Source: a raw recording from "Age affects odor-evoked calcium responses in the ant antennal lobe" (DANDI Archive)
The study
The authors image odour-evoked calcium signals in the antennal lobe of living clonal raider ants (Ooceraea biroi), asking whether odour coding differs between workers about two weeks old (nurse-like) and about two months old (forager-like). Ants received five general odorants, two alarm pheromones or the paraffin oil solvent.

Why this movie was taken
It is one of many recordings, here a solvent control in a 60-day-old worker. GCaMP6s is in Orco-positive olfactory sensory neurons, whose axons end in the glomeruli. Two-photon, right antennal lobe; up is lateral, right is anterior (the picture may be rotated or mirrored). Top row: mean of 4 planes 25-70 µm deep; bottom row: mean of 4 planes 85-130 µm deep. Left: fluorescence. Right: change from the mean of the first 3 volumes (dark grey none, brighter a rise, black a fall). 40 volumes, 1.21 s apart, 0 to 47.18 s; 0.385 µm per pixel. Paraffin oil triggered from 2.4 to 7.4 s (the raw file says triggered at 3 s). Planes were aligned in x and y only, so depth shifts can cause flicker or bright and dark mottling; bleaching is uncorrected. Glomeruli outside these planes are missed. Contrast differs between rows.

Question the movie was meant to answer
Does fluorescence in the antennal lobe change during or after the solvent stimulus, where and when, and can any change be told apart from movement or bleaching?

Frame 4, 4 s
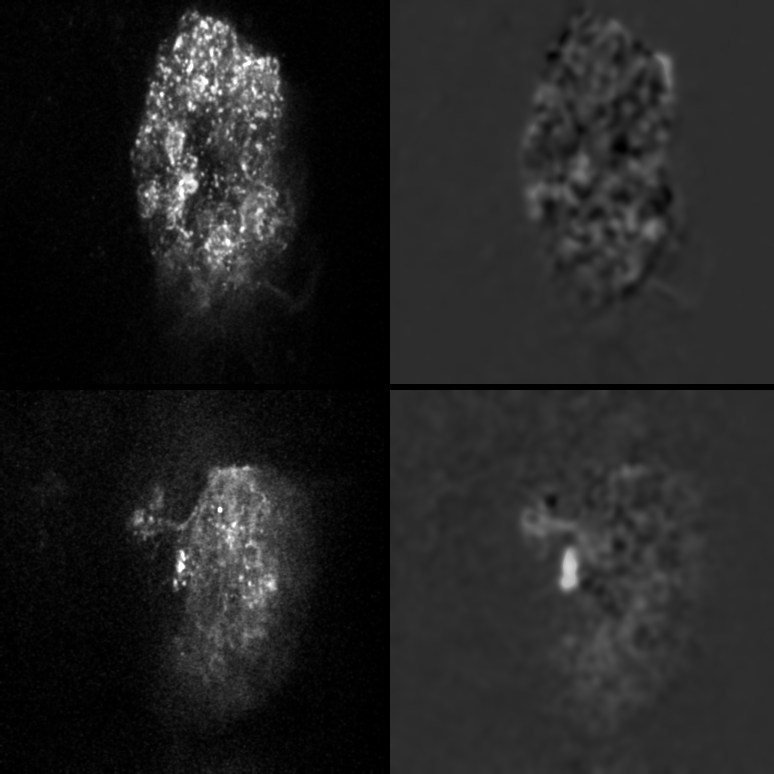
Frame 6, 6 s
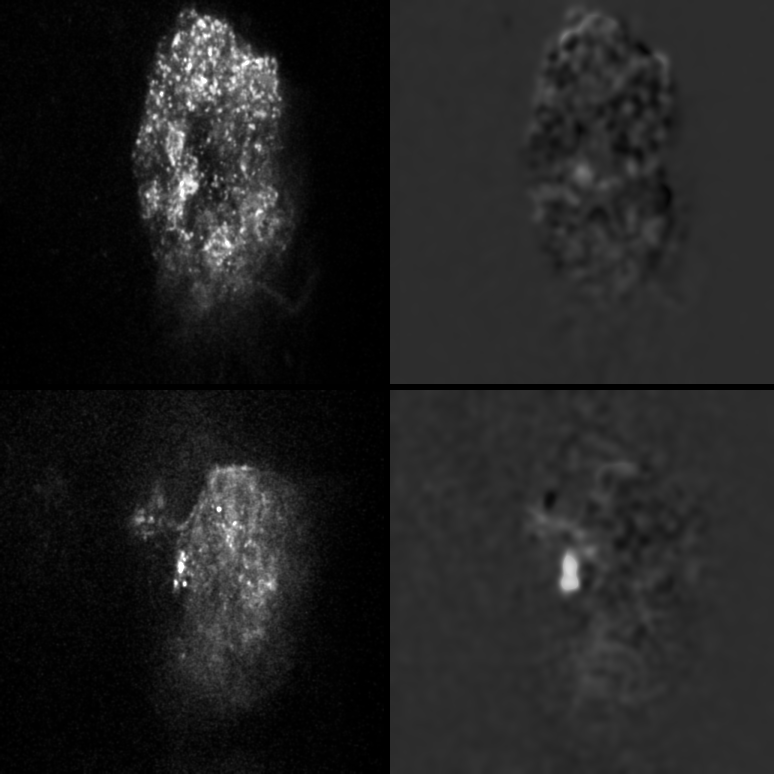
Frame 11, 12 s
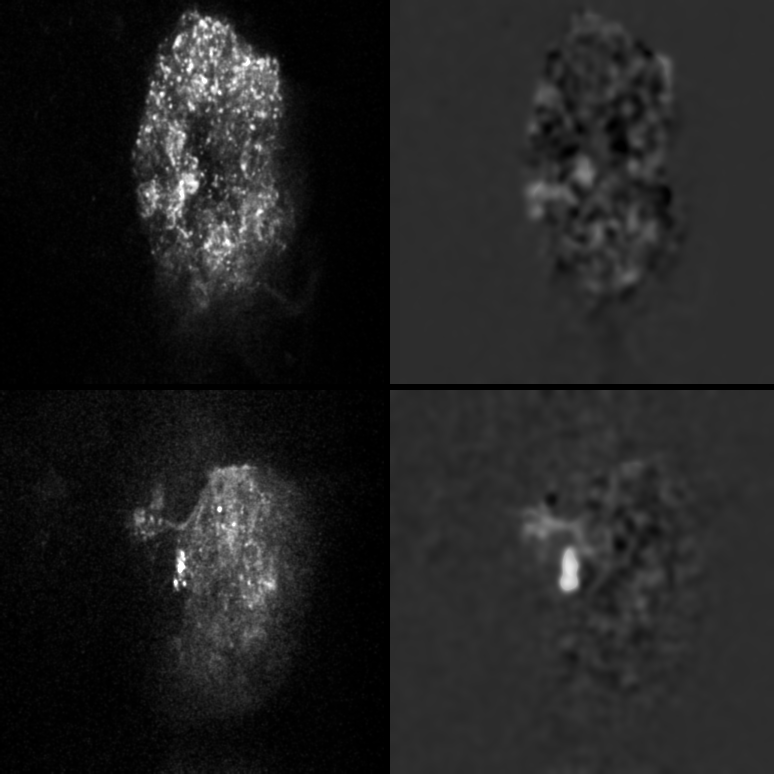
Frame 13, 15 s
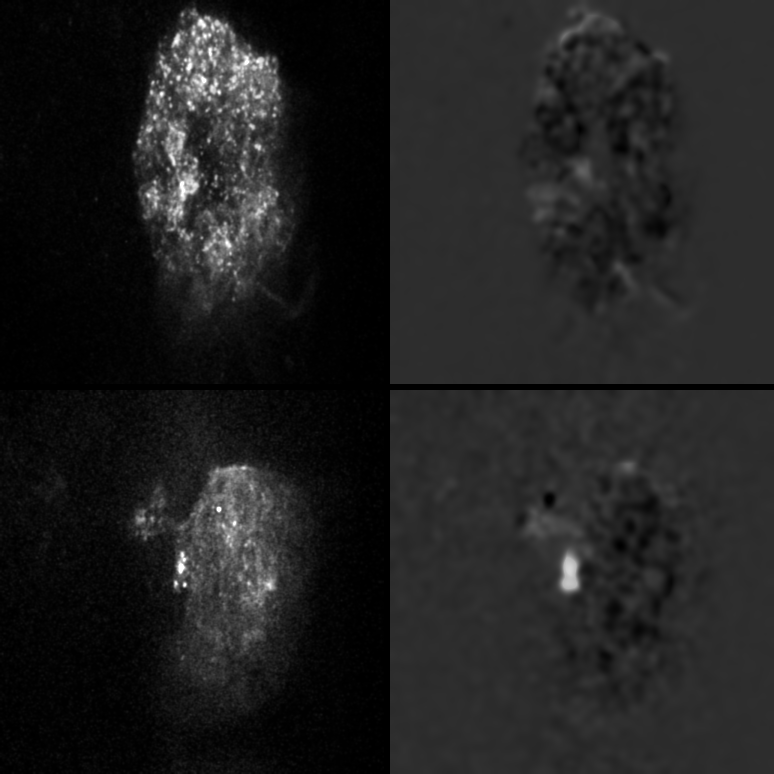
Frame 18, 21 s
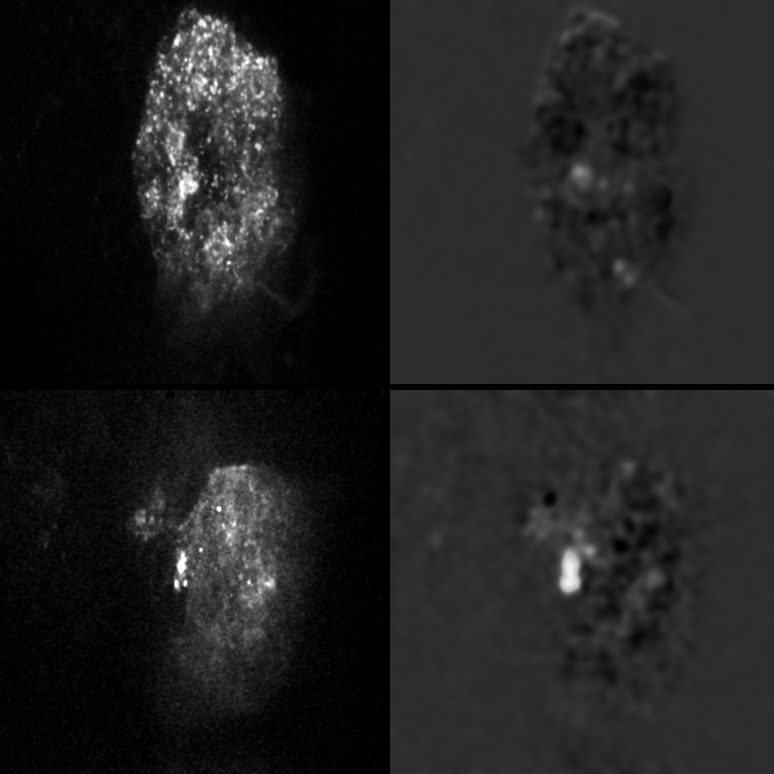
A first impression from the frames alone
A small group of terminals brightens at solvent onset and stays bright for over 40 s. Seen: puncta already visible at rest brighten strongly within one volume at 4 s, keep the same arrangement and never return to rest. At 46 s, with the deep planes realigned, the medial puncta remain well above rest. Known: GCaMP6s should decay within seconds of a brief calcium transient. Inference: tonic firing of a few sensory neurons, calcium overload in damaged axons, or a lasting step in local depth. The first would be an unusual step-like response to a solvent control. The shared fluctuation with surrounding mottling favours at least some depth contribution.

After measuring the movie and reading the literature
Few ant smell axons brighten and stay bright
In one of three ants given only the odourless solvent, four or five tiny spots of smell-nerve axon brightened about 1.5- to 3-fold within about a second, around the time the valve opened, and stayed bright for the remaining 43 s; brain movement explains some flicker but probably not the rise, whose cause is untested.

The decisive tests cannot be run here: the neighbouring raw planes, a repeat in this ant and a red marker are not in the decoded movies. What follows rests on one event in one ant.

The antennal lobe receives axons of odour-sensing neurons, here carrying the calcium reporter GCaMP6s. In this solvent trial, four or five puncta at the posterior edge of the deep lobe brightened between volumes 3 and 4 and were still bright at 47 s. The weakest rose from 189 to 633 units at once and to 1,099 by frame 21; others clip the display. The first reader's step and persistence are confirmed, though two puncta were barely visible at rest and two other puncta at the edge of the cluster did not change.

Depth motion is real. A curved fibre and a side glomerulus brighten with the cluster at frames 4-6, and all dip at frame 7. That dip gives one well-matched volume: surroundings correlate with rest at 0.985, as rest volumes do with each other. Four cluster puncta are then 1.31 to 2.44 times rest; none of 100 controls exceeds 1.27. Planes shift independently in this movie, so I repeated this with 13 controls that appear to share the cluster's plane; none exceeds 1.23. A near match at frame 16 agrees, though one control punctum, (160,200), rises too. One lobe-edge measure matches slightly less well at frame 7 (0.880 against 0.896-0.910). I therefore favour a true local rise at about 0.8, with depth ripple, and do not call depth excluded.

A general solvent response is unlikely: 0 of 2 other solvent ants show the step, and it precedes by one volume the earliest odour response in this ant. It coincides with valve timing and a lobe movement; one event cannot exclude coincidence.

A similar cluster rises lastingly in 1 of 5 other movies, after ethylpyrazine in another ant, but some control puncta there change as much, so it is weak support. In the present ant, odour-driven puncta stay up for 10-25 s, so slow axonal calcium is plausible. Calcium loading in stressed axons is a strong rival. One colour cannot separate them, and neither cause was tested.

The passages of the paper that I read do not report this, and frames 4-5 fall in its baseline window. Fly work already shows sustained presynaptic calcium in olfactory neurons (PMC6581506). What is left as new is a lasting rise at a few puncta without odour, seen once: mainly a caution about baseline windows and solvent controls.

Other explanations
1. Lasting local depth step, about 0.2. For: fibre and side glomerulus brighten with the cluster at frames 4-6; cluster-fibre correlation 0.13-0.63; upper puncta nearly return at frame 7; (160,200) also rises. Against: frame 7 and isolated difference image. Only one volume is cleanly matched, and a deformation confined to this spot would escape the controls.
2. Calcium loading or injury, perhaps set off by the frame 4 movement, about 0.3. For: no decay. Against: no obvious swelling or fragmentation by eye, which does not exclude it. Not tested.
3. Solvent, residual odour or air pulse, about 0.2. For: frame 4 spans 3.6-4.8 s, just after the nominal 3 s trigger. Against: one volume before the earliest odour response in this ant (frame 5); absent in 2 of 2 other solvent ants; outlasts the pulse by 40 s.
4. Spontaneous tonic firing that began then, about 0.25. One event cannot reject coincidence.
5. Saturation, splice, bleaching: rejected. Clipping hides size, not the step; bleaching goes the wrong way.

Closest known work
Nearest opened: PMC6581506, Drosophila ORN axon-terminal calcium stays up through 2 min of fluctuating odour. Same: sustained presynaptic calcium. Differs: continuing odour, glomerular average. Left as new: a lasting rise at a few puncta without odour, seen once, cause unknown.
PMC5960692 (opened): Drosophila ORN axons show calcium changes outlasting a 10 s odour. Differs: odour-evoked, glomerular.
PMC8270923 (opened): separates axons within Xenopus glomeruli; unstimulated traces scarcely show events. Differs: no lasting step.
PMC8691435 (opened): clean air drives most imaged honeybee glomeruli. Differs: glomerular and reproducible.
PMC13733831 (opened, short abstract only): tests spontaneous OSN activity in clonal raider ant pupae. Differs: pupae.
PMC8973397 (not opened, abstract): calcium rise in cut mouse sensory axons in vitro; relevant to the overload rival.
PMC11265976 (source, opened). Their earlier study of 3-month-old ants (reference 18) was not returned by search and not read.

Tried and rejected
Depth as the whole cause: disfavoured by one matched volume, controls in the likely same plane and a near match. Could processing have made it? Each row averages 4 planes 15 um apart, so bright puncta could enter from unseen planes, and planes are aligned separately; averaging also hides which plane holds the cluster. x-y alignment is excluded as cause of the onset (shift under 1 px at frame 4); depth is only made unlikely. Smoothing and clipping could not make the step. Fibre regression: predicted values at rest depth exceed those seen at rest, but r is only 0.13-0.63 and frame 7 falls below prediction, so it was set aside. Top-row signal near the same x, y: 1,139-1,168 to 1,540 at frame 4, near 1,190 by frame 15; it brightens briefly with the cluster and does not dim, but it is not the unseen adjacent plane that the refutation test needs. The ethylpyrazine cluster as clean support: weakened by its control puncta. Glomerulus identity: not possible.

